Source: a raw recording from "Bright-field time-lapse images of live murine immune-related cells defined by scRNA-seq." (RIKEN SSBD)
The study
The depositors filmed single live mouse cells without labels, then isolated each with an automated cell picker and assigned its type by single-cell RNA sequencing. One set covers three cell lines (T cell, leukemia, hematopoietic progenitor), apparently imaged as a mixture (inferred from the file name); another covers primary blood CD4+ T, CD8+ T and B cells.

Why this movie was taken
It is one of many recordings linking a cell's bright-field appearance over time to its sequenced type. This cell was assigned to the leukemia line. Greyscale transmitted light, one focal plane, Nikon Ti2-E inverted microscope, 20x objective; brightness is optical contrast and depends on focus, not a reporter. There are 30 frames, 1 min apart, from 0 to 29 min. The field is a 32 x 32 µm crop, enlarged 4x to 400 x 400 px (0.08 µm per pixel), with one fixed contrast. The crop appears re-centred on the cell in each frame, so travel across the dish cannot be read. No treatment, stimulus or control is recorded; medium, temperature and substrate are unknown. The recording was not chosen for an event and may be uneventful.

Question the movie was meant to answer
What do the outline, surface and internal texture of this cell look like over 29 min, and do they change?

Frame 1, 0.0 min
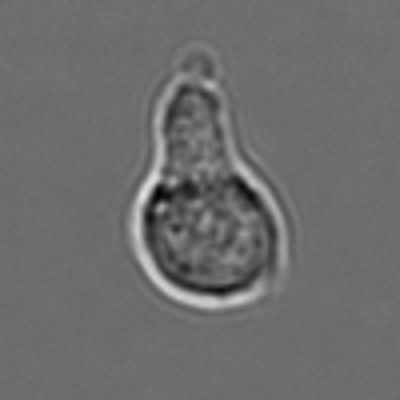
This is a single mouse leukemia-line cell, a blood-type cell that in many lines grows loosely attached or in suspension. Beneath its plasma membrane, an actin-myosin cortex pulls the surface toward a sphere, while actin polymerisation or cytoplasmic pressure pushes it outward. In other leukocytes, an imbalance between the two ends gives a polarised shape, with a protrusive front and a contractile rear or uropod. The recording asks how stable this cell's outline, surface and internal texture are over half an hour with no recorded stimulus. Its identity comes from later sequencing, not from its appearance.

The cell is already strongly polarised: a rounded body about 11-12 µm wide narrows into a blunt, cytoplasm-filled extension about 5 µm wide and 8 µm long, tipped by a small, paler bulge that could be a bleb or a thin membrane fold. A resting sphere would not hold this form, so the cortex is probably working asymmetrically. One frame cannot say whether the extension is a front, a uropod or a retracting process. The body probably houses the nucleus, though no nuclear border is clear, and dense granules or vesicles cluster where it meets the neck. The edge is continuous around most of the cell, with no obvious swelling or fragmentation, so it looks intact.

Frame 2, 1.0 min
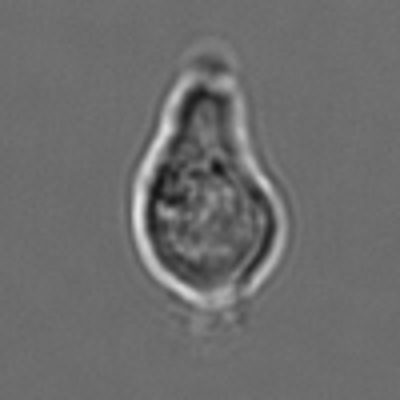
Within a minute the cell remodels both ends while keeping its polarity, so its cortex is active rather than locked in shape. The abrupt shoulder between body and extension has relaxed into a smooth taper, and the dense granules now reach further toward the extension. Cytoplasm has probably redistributed into the neck as cortical tension there eased, since overall length and maximum width barely change.

The rounded end opposite the extension has become more pointed, and a faint, textured fringe about 2-3 µm deep now lies beyond it. This could be a thin actin-driven lamella or ruffle, which would make this end a candidate front and the extension a possible uropod. The extension's rim thickens and its tip darkens while one body flank keeps the same edge contrast, so the tip has probably shifted in height or tilted. The pale cap also looks broader, but the same height change could blur it, so it is weak evidence for protrusion at that end; re-centring hides any travel. A smooth curved line inside one flank could be part of the nuclear border or a membrane fold.

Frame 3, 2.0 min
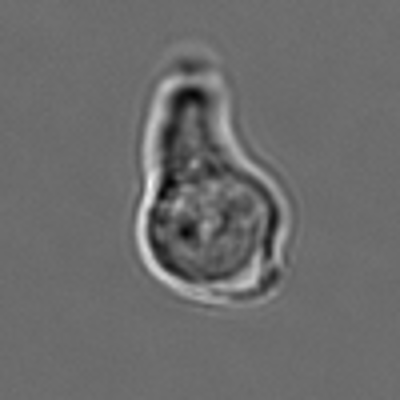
The cell wraps a thin, granule-free skirt around one side of its rounded end, while the body rounds up and the neck narrows again. The skirt is about 1.5 µm deep along the front and 2-3 µm at its corner, and it replaces the textured fringe, so this end remains the more active one. Its smooth lower margin could belong to a bleb, in which pressure drives membrane past a detached cortex. Its corner, however, carries a dark fold and a doubled edge, which suits a thin lamella curling against the body at least as well. Frames a minute apart cannot show how fast it formed.

The curved line in the flank now runs on as the skirt's inner boundary. It probably separates the granular body from clear peripheral cytoplasm, as nuclear edge, old cortex or fold, making a focus artefact less likely.

The sharper neck shows that the earlier taper was transient, perhaps through renewed cortical contraction. The extension itself persists, which favours a uropod-like rear without proving it. A dense spot now lies deeper in the body, by granule movement, rotation or focus.

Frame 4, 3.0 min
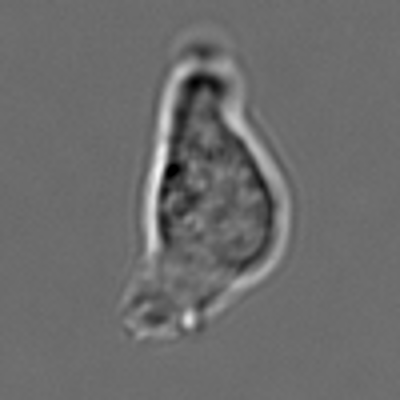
The cell replaces its thin skirt with a larger protrusion from the opposite side of the same end, lengthening from about 18 to 21-22 µm within a minute. The new protrusion reaches roughly 5-6 µm past the granular body. Its low contrast, weak edge halo and irregular, folded margin suit a flattened, actin-driven lamella with ruffles better than a pressure-inflated bleb. The cell probably retracted the old skirt and protruded anew, though rolling about its long axis could have carried the same one across. A bright point at the protrusion's margin may be a fold or vesicle.

Repeated protrusion here strengthens the case for this end as the front. The opposite extension keeps its blunt tip, as a uropod might, but the body now tapers into it, so the neck has largely opened again. Cytoplasm has probably shifted along the cell as cortical tension changed. Dense material is now prominent at one flank, but individual granules cannot be matched across this gap.

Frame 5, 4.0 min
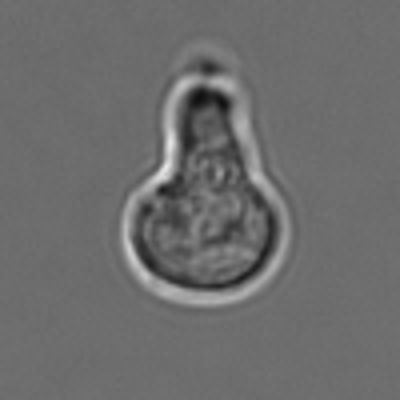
The cell withdraws its lamella within a minute and gathers the body back into a smooth bulb, so the protrusion was short-lived. Length falls from about 21-22 to 18 µm, leaving the rounded end with an even, fully convex edge and no ruffles. Actin there has probably disassembled while cortical tension pulled membrane and cytoplasm inward. The uniform bright rim suits a thicker, rounder body, although the lamella could partly have folded over or under the cell. A pale, lens-shaped outline inside that end might be such a fold, or the nuclear edge.

The neck sharpens again, now with a shoulder on both sides, and ring-like vesicles crowd its base. A narrow neck has twice accompanied a rounded body, so the two may be mechanically linked, with cytoplasm shifting between compartments; minute sampling cannot establish a rhythm. The extension persists, still compatible with a uropod. The opposite end remains the more dynamic, but it is not a steadily advancing front.

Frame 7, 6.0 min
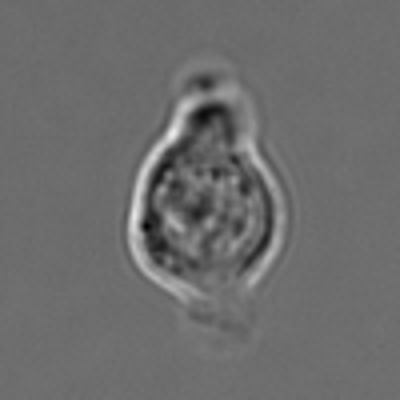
The cell shortens its uropod-like extension and then protrudes again at the opposite end. At 5 min the shoulders slope into a cone and the neck shortens while the rounded end stays smooth. By 6 min the extension is a stub about 3-4 µm long, roughly half its earlier length, and a thin, low-contrast lamella reaches about 4-5 µm from the other end. The bright edge halo opens where the lamella emerges, as expected for a thin sheet, and a dark fold crosses it, so actin-driven ruffling is more likely than a bleb.

This second lamella, like the one at 3 min, accompanies an opened neck, strengthening the link between the two ends. Rear contraction may push cytoplasm forward, or the body may simply be widening into the neck; re-centring hides which part moved. Dense granules now line one flank nearer the lamella, by flow or rotation. The capped tip persists, so polarity is probably maintained while the front protrudes intermittently.

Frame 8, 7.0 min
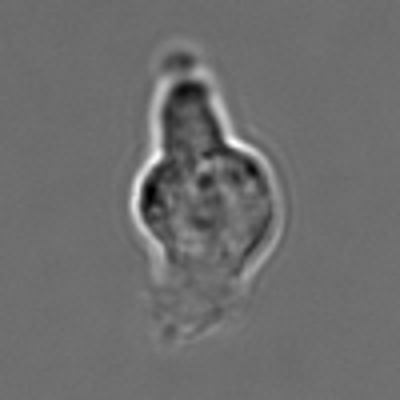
The cell widens its lamella and re-forms a long neck at the same time, so it now stretches at both ends. The sheet reaches about 6 µm beyond the granular body and is about 8 µm across, with a folded, ridged margin that fits actin-driven ruffling. One flank curves inward where the body enters it, so cytoplasm is probably feeding a spreading front. Unlike the lamella at 3 min, this one has outlasted a minute.

The stub has become a column about 6 µm long and 4-5 µm wide, with sharp shoulders and its pale cap intact. A contractile ring of cortex could be squeezing the rear, or the body may be moving forward while the tip lags, perhaps attached; re-centring hides which. Dense granules gather around the shoulders and neck base rather than filling the column. A sharp neck with a broad lamella weakens my earlier link between protrusion and an opened neck: the two ends can evidently change independently.

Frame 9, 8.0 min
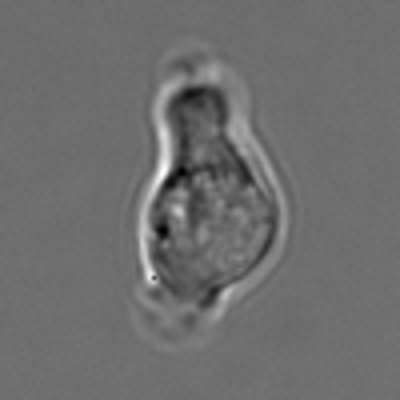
The cell moves its granular body into the base of the lamella while both ends stay extended. Overall length is unchanged at about 21-22 µm and the lamella's faint outer edge holds its distance from the rear tip, but the body's front boundary lies nearly 2 µm farther forward. The clear zone ahead of the granules therefore shrinks from about 6 to 4-5 µm, and the body's widest level shifts toward the front. Rear cortical contraction probably drives this cytoplasm forward. The remaining front has exchanged its ridged margin for a faint, smooth lobe, so it may be a relaxed sheet or a low bleb; a slight focus change could also hide ruffles.

The sharp shoulders relax into slopes as the body tapers into the extension, which keeps a rounded, slightly swollen end. A pale band and a doubled edge along one flank suggest a thin membrane fold there. Dense granules now line an arc at the neck base, possibly around the rear of the nucleus, which would fit a granule-rich region behind it.

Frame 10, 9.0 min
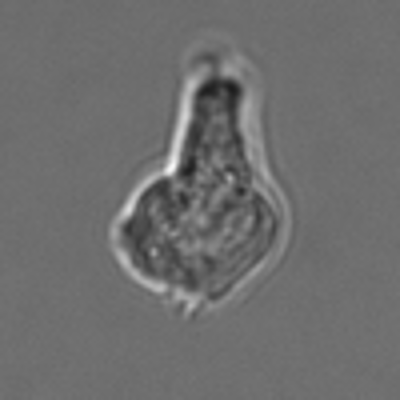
The cell withdraws its second lamella, leaving a ragged tuft about 1-2 µm long, probably collapsed ruffles or short retraction fibres. Length falls from about 21-22 to 19 µm. Front actin has probably disassembled while the cortex pulled membrane back. Because the body had already moved into the base of the sheet a minute earlier, some of the lamella was probably absorbed by advancing cytoplasm as well as pulled in.

The body widens sideways from about 11 to 13 µm and turns angular, so returning cytoplasm probably spreads laterally; flattening or rolling could also contribute. Several curved lines now run parallel to one flank, perhaps membrane folded during withdrawal or part of the nuclear border.

The extension loses its swollen end and becomes a straight taper about 7-8 µm long, narrowing to 3-4 µm. Cortical squeezing or stretching against a lagging tip could explain this. The granule arc has broken up and coarse texture extends into the extension, suggesting organelles moved rearward, though a focus shift may sharpen them. Its persistence still fits a uropod.

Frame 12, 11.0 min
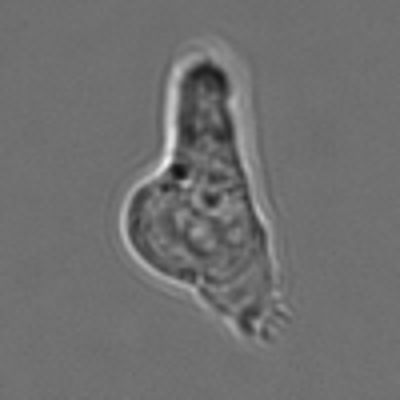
The cell rounds up and then protrudes again, pushing a lobe obliquely from one side of its front. At 10 min the body narrows from about 12-13 to 10 µm while the tuft persists and broadens. By 11 min a tapering lobe reaches about 5-6 µm beyond the granular body, tipped by finger-like ridges 1-2 µm long. These fit ruffles or short actin bundles, so the 9 min tuft was probably not just collapsed membrane, as I had suggested, but may have included active ruffling.

One flank now runs almost straight from the extension into the lobe while the other bulges, so cytoplasm has probably been drawn toward a new protrusion site; rolling could also reposition it. Curved lines at the lobe's base may mark the nuclear edge or folds.

The extension stays about 8 µm long. The dark, round core of its pale cap fades from view between 10 and 11 min, leaving only a faint pale arc around the tip. The round body may have moved over or under the tip or out of focus, so this frame cannot show that the cell reabsorbed it. A dense granule about 1 µm wide now stands out at the neck.

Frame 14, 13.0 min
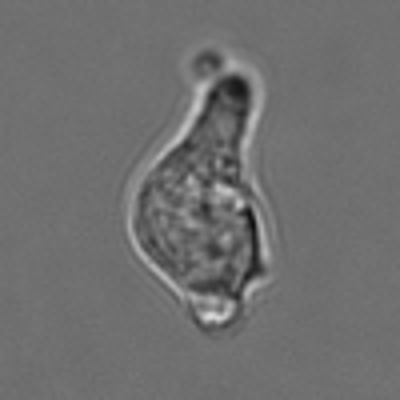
The cell retracts its third lobe within a minute and redeploys membrane at several sites on the same end, so its front keeps relocating without advancing steadily. At 12 min the body widens to about 12-13 µm, leaving a ruffled fringe about 2 µm deep and a smooth bulge along one flank. By 13 min it has narrowed to about 10-11 µm, and a rounded cap about 4 µm wide replaces the fringe. That cap could be a bleb or a ruffle curled upward. The cap, like the flank bulge before it, has a dark outer and bright inner edge, the reverse of the extension's edge, so both structures probably stand off the focal plane. The bulge gives way to a straight, dense crease ending in a small spike, probably folded membrane drawn in by the contracting cortex.

The uropod-like extension bends and tapers to about 3 µm near its tip. A round body about 2 µm across is clear beside that tip at 12 min and sharpens by 13 min. It matches the size of the dark-cored bulge seen at the tip until 10 min, so it is probably the same object back in view rather than a new bleb. Attached debris and a stable vesicle are both possible.

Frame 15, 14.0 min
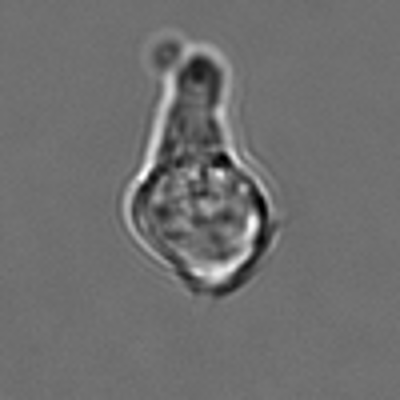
The cell absorbs its front cap and flank spike into a compact, rounded body, ending another brief round of protrusion. Total length falls by about 1 µm while the body widens from about 10 to 11 µm, as expected if cortical tension pulls membrane and cytoplasm inward. A thick, dark rim backed by a bright inner crescent now lines the front. This is the reverse of the edge contrast around the extension and the opposite flank, so a shift of focus over the whole cell cannot explain it. The front has probably tilted or lifted out of the plane, although thick folded membrane could add to the effect. Only a thin flap remains on one flank.

The uropod-like extension straightens and stays about 8 µm long, with shoulders re-forming on both sides. Dense material lines up across the neck base, including a patch just over 1 µm wide, while the rounded region ahead of it looks clearer with coarse dark patches. This arrangement supports organelles packed behind a nucleus, though no complete nuclear border is visible.

The small round body stays beside the tip as the extension swings, so it is probably attached, as stable vesicle, bleb or adherent debris.

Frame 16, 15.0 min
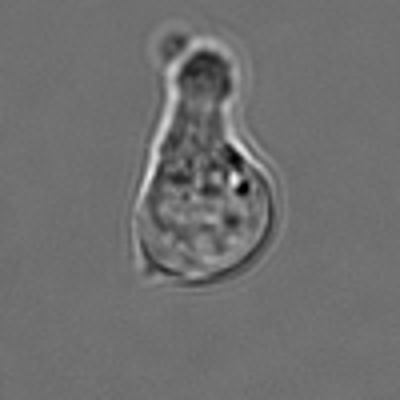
The cell settles its front and moves its small remaining protrusion to the opposite flank. The thick rim and bright crescent give way to a thin, evenly curved edge, as expected if the raised or tilted front has dropped back near the focal plane; stored membrane may also have spread back over the body. The flap seen at 14 min is gone. A pointed flap 1-2 µm long now sits at the other front corner, beside a clear margin outside the granular body. It may be a new protrusion, or a fold carried around by rolling.

The shoulder on that side opens into a straight flank while the other stays angled, so cortical tension around the neck is probably uneven. The uropod-like tip swells from about 3.5 to 4 µm above a narrower stalk, as at 8 min, perhaps because contraction squeezes cytoplasm into it. The round body still accompanies the tip, supporting attachment. Two dense granules, each about 1 µm wide, now stand out near the angled shoulder; their origin cannot be traced.

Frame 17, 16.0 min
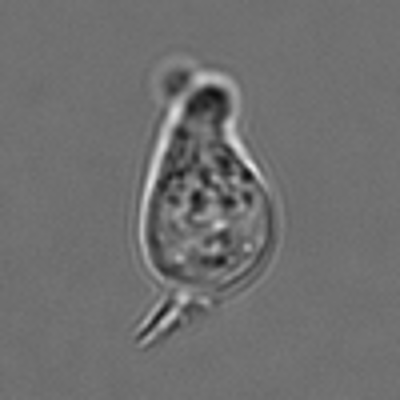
The cell sends out a new kind of protrusion from its front while drawing in its uropod-like end. A straight, narrow process about 5 µm long and just under 2 µm wide now leaves the rounded end, beside a ragged tuft, near where the small pointed flap sat at 15 min. Its parallel dark and bright lines suit a ruffle or folded lamella seen edge-on, or a bundle of actin-rich spikes, better than a rounded bleb. It could also be a retraction fibre stretched from an attachment, which re-centring prevents me from testing.

The rear extension shortens to a knob about 3-4 µm long and 3.5 µm wide as the body tapers into it, so rear cytoplasm has probably merged with the body, with cortical contraction a likely driver. Many separate granules, up to about 1 µm wide, now spread across the rear half of the body, while the two conspicuous ones lose their strong contrast. Organelles have probably mixed, though refocusing could contribute. The bud still follows the tip, supporting attachment.

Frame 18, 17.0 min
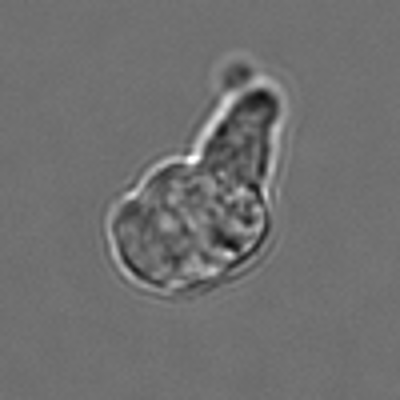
The cell swaps its narrow front process for a broad, thick lobe on the same side, bending its body away from the extension's axis. The body widens from about 10 to 12-13 µm, and no thread remains where the process stood. The process was therefore probably withdrawn, or engulfed as cytoplasm advanced around it. The lobe's rounded edge and strong rim suit pressure-driven bulging more than a flat lamella. A shallow notch separates it from the flank, perhaps a band of stiffer cortex. The front may be turning, but rolling could mimic this.

The uropod-like extension re-forms to about 8 µm, tapering from 5-6 µm at the neck to about 3.5 µm near its tip, so its merging at 16 min was temporary. Cortical contraction at the neck, or body movement away from a lagging tip, could explain this. The bud still follows it.

Coarse granules now gather along the flank opposite the lobe, leaving the lobe smoother. The scattered organelles of 16 min thus did not stay mixed, although rotation or refocusing could contribute.

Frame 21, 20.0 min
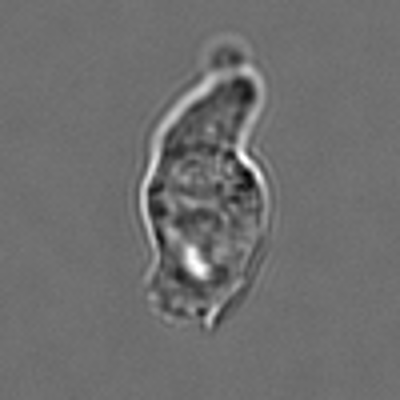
The cell absorbs its thick lobe, rounds up, then protrudes a new front on the other side of that end, so the turn suggested at 17 min did not persist. By 18 min a smooth bulb about 10-11 µm wide replaces the lobe and notch, as cortical tension would produce. At 19 min a ruffled tuft about 2 µm across emerges beside the granule-rich flank. By 20 min a thin, ragged lamella reaches about 4 µm beyond the body, its flank edged by a spike-like fold. Actin polymerisation probably drives this spread; a bright streak at its base may be folded membrane or a fluid-filled gap.

The uropod-like extension shortens to a knob at 19 min, then lengthens to about 7 µm as the lamella spreads, stretching the cell from about 17 to 21 µm. The round body at its tip fades almost completely at 18 min and is plain again at 19 min, so it can overlap the tip or lose contrast without being lost. Granules first line one flank in a beaded row, then cluster mainly at the neck on that side, probably carried rearward by flow, though rolling could contribute.

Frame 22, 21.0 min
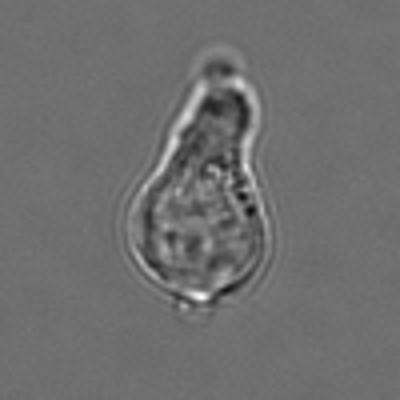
The cell pulls its lamella back within a minute and rounds its front, another brief protrusion that fails to become a lasting advance. Length falls from about 21 to 17-18 µm while the body widens from about 10 to 11 µm, so cortical tension has probably drawn cytoplasm back and spread it sideways as front actin disassembled. Only a faint fringe 1-1.5 µm deep remains. The bright streak inside the lamella's base is gone, leaving a small bright crease at the front edge; a membrane fold or fluid-filled gap that closed during withdrawal would explain this, though refocusing could contribute.

A clear crescent about 1.5 µm wide now lies along one flank, perhaps a low bleb or organelle-free cortical cytoplasm. On the other flank, granules spread from their cluster into a single file beside a faint straight line, as if confined between nucleus and membrane. The uropod-like extension straightens into a cone with a softer neck. Its bright rim is interrupted where the round body lies against it; overlap of two edges would look the same, so this does not show that their membranes are continuous.

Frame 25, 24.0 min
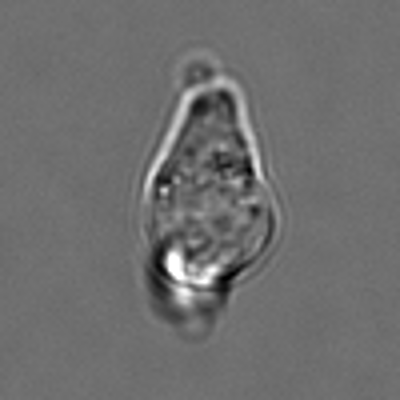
The cell goes through another front cycle, tilting or lifting its front edge, settling it, then pushing out a thick new protrusion. At 22 min a broad dark rim with a bright inner crescent wraps the front, reversed from the edge contrast at the extension and flanks, and by 23 min only a thin, even edge remains. The same sequence occurred at 14-15 min. With the rear unchanged, a whole-cell focus shift is unlikely, so the front has probably moved out of the focal plane and back; folded membrane could thicken it as well. By 24 min a lobe about 7 µm wide reaches 4-5 µm from one side of the front. Its strong reversed contrast and blurred tip show that it lies well off the plane, as a raised ruffle or bleb would, rather than a flat lamella.

The uropod-like extension narrows at 22 min, then broadens into a cone as the lobe appears, perhaps as cytoplasm redistributes. A dark arc briefly crosses the neck base, but granules lie on its body side, so it may be a constricted cortex or fold rather than the nuclear edge. Those granules cluster toward one flank at 23 min, then disperse across the rear body. The round body stays with the tip.

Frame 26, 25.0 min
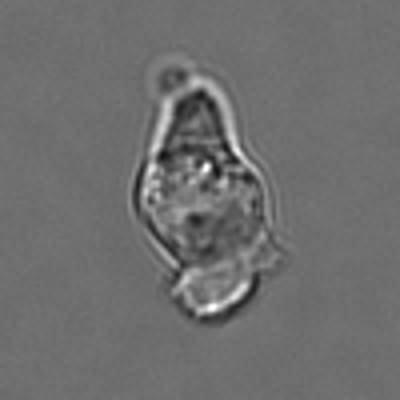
The cell reshapes its raised front protrusion into a smooth, clear lobe and pushes a thin flap out beside it. The lobe, now about 6 µm wide and 4 µm deep, is sharper and its reversed edge contrast is weaker, so it has probably moved toward the plane of the body without fully reaching it. Its rounded edge and lack of granules fit a bleb, with the pale line across its base perhaps marking old cortex that holds organelles back; a curled or lifted lamella fits about as well. The neighbouring flap, about 2-3 µm long, is ragged and low in contrast, more like an actin-driven ruffle. Pressure and polymerisation may therefore be acting side by side at this front.

The rear cone narrows back into a uropod-like extension about 6 µm long with clearer shoulders, suggesting renewed neck contraction. Granules regroup on the body side of a dark arc across its base, as at 22 min, so that arc probably marks a recurring constriction or fold. The round body still accompanies the tip.

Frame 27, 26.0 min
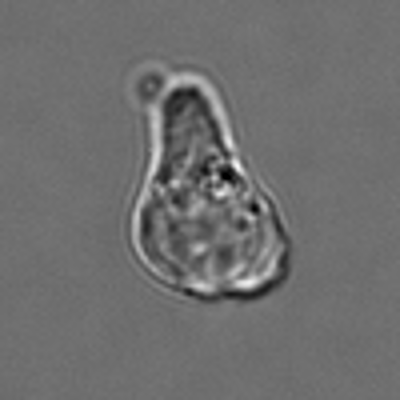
The cell merges its clear lobe and ragged flap into one broad front, ending another protrusion cycle within a minute. Length falls from about 19 to 17-18 µm while the body widens from about 11 to 12-13 µm, so cortical contraction has probably drawn the lobe back as cytoplasm spread sideways. Body cytoplasm could also have filled the gap between the two protrusions. The pale line across the lobe's base is gone, as expected if old cortex broke down after a bleb, though an unfolding lamella would also lose it. A thick rim with a bright inner crescent, notched midway, now edges the front, as at 14 and 22 min. The rear keeps its usual edge contrast, so the front alone has probably tilted or lifted from the plane, with the notch perhaps marking where lobe and flap joined.

The dark arc at the neck base disappears as the shoulders relax into a smooth taper, so any constriction there was temporary. The uropod-like extension stays about 7 µm long but becomes blunter, perhaps refilled by cytoplasm. Dense granules cluster toward one side of its base, by flow or rolling, and the round body stays beside the tip.

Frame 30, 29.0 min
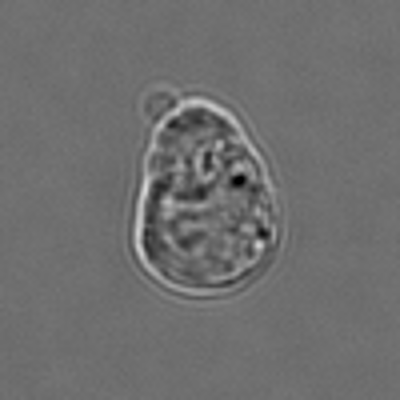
The cell draws its uropod-like extension into the body while its front stays quiet, losing its neck for the first time. By 27 min the thick front rim has become a thin, even edge, as the front settles back near the focal plane once more, and one shoulder briefly sharpens. The extension then broadens at 28 min and merges into an egg-shaped body by 29 min. Length falls from about 18 to 15-16 µm with little widening, so cortical tension has probably rounded the cell as neck constriction eased; some added height or tilt is also possible. The narrower rear end shows that polarity is weakened, not gone. Similar shortening at 6 and 16 min reversed, so this may too.

Granules first band across the neck base, then disperse, with two dense ones along one flank, probably as the compartments merge. A dark transverse band remains, perhaps a nuclear edge or fold. The round body beside the rear has kept its 2 µm size since at least 12 min, and the matching object at the tip from the start is probably the same one. Blebs typically retract over 1-2 min (PMC4632591), so adherent debris or a stable vesicle is likelier.

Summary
This leukemia-line cell keeps a rounded body with a changeable front and a blunter, uropod-like extension at the other end. Actin polymerisation and cytoplasmic pressure probably push the front out, while the contractile cortex pulls it back and narrows the neck. After a thin, folded skirt at 2 min, the cell extended thin lamellae at 3, 6-8 and 20 min, and a ridge-tipped lobe at 11 min. At 8 min the granular body moved nearly 2 µm into the base of a lamella whose edge held still; a minute later the lamella was gone. It formed a narrow process at 16 min and thick lobes at 17 and 24-25 min. Most of these withdrew or changed form within one to three minutes, often from a different site on the same end. The extension shortened at 6, 16 and 19 min but re-formed each time. Granules repeatedly gathered on the body side of the neck, then dispersed. After 26 min the front stayed quiet, and by 29 min the extension had merged into an egg-shaped body about 15-16 µm long. Re-centring hides whether the cell migrated.

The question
The movie answers the question clearly for the outline, but only partly for surface and texture. The outline changes throughout: pear-shaped at 0 min, with a shortened rear and a lamella at 6 min, bent and capped at 13 min, stretched at 20 min, and egg-shaped at 29 min. Cell length, without the round body at the rear tip, ranges from about 16 to 23 µm. The surface alternates between smooth edges (4, 15, 29 min) and folds, ruffles or lobes (3, 7, 20, 25 min), but bleb and lamella often cannot be told apart. The interior stays granular while its pattern shifts, as at 0, 16, 20 and 29 min; flow, rolling and refocusing remain mixed. One cell cannot show that these features typify its sequenced type: in two other recordings of the same line, one cell keeps a rear knob with a restless front, while another stays mostly round and protrudes briefly.

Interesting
1. The front shows a dark outer rim with a bright inner crescent at 14, 22 and 26 min, each time replaced by a thin edge in the next frame. This reverses the edge contrast at the rear in the same frames, so the front probably tilts or lifts out of the focal plane and settles again. Confidence is moderate that height is involved, low on direction and on any role for folded membrane. Fast z-stacks with membrane and F-actin labels would test this.

2. The two ends seem only loosely coupled: a broad lamella accompanied an open neck at 6 min but a sharp neck at 7 min. Rear contraction may not simply drive the front; moderate to low confidence from few cycles. Imaging myosin and actin every few seconds, with and without Rho-kinase or Arp2/3 inhibition, would test this.

3. A round body about 2 µm wide stays by the rear tip from 12 to 29 min, and the object of matching size at 0-10 min is probably the same one, hidden at 11 min and nearly so at 18 min. Blebs typically retract over 1-2 min (PMC4632591), so debris or a stable vesicle is likelier. Membrane and cytoplasmic dyes, with photobleaching to test continuity, would distinguish them.

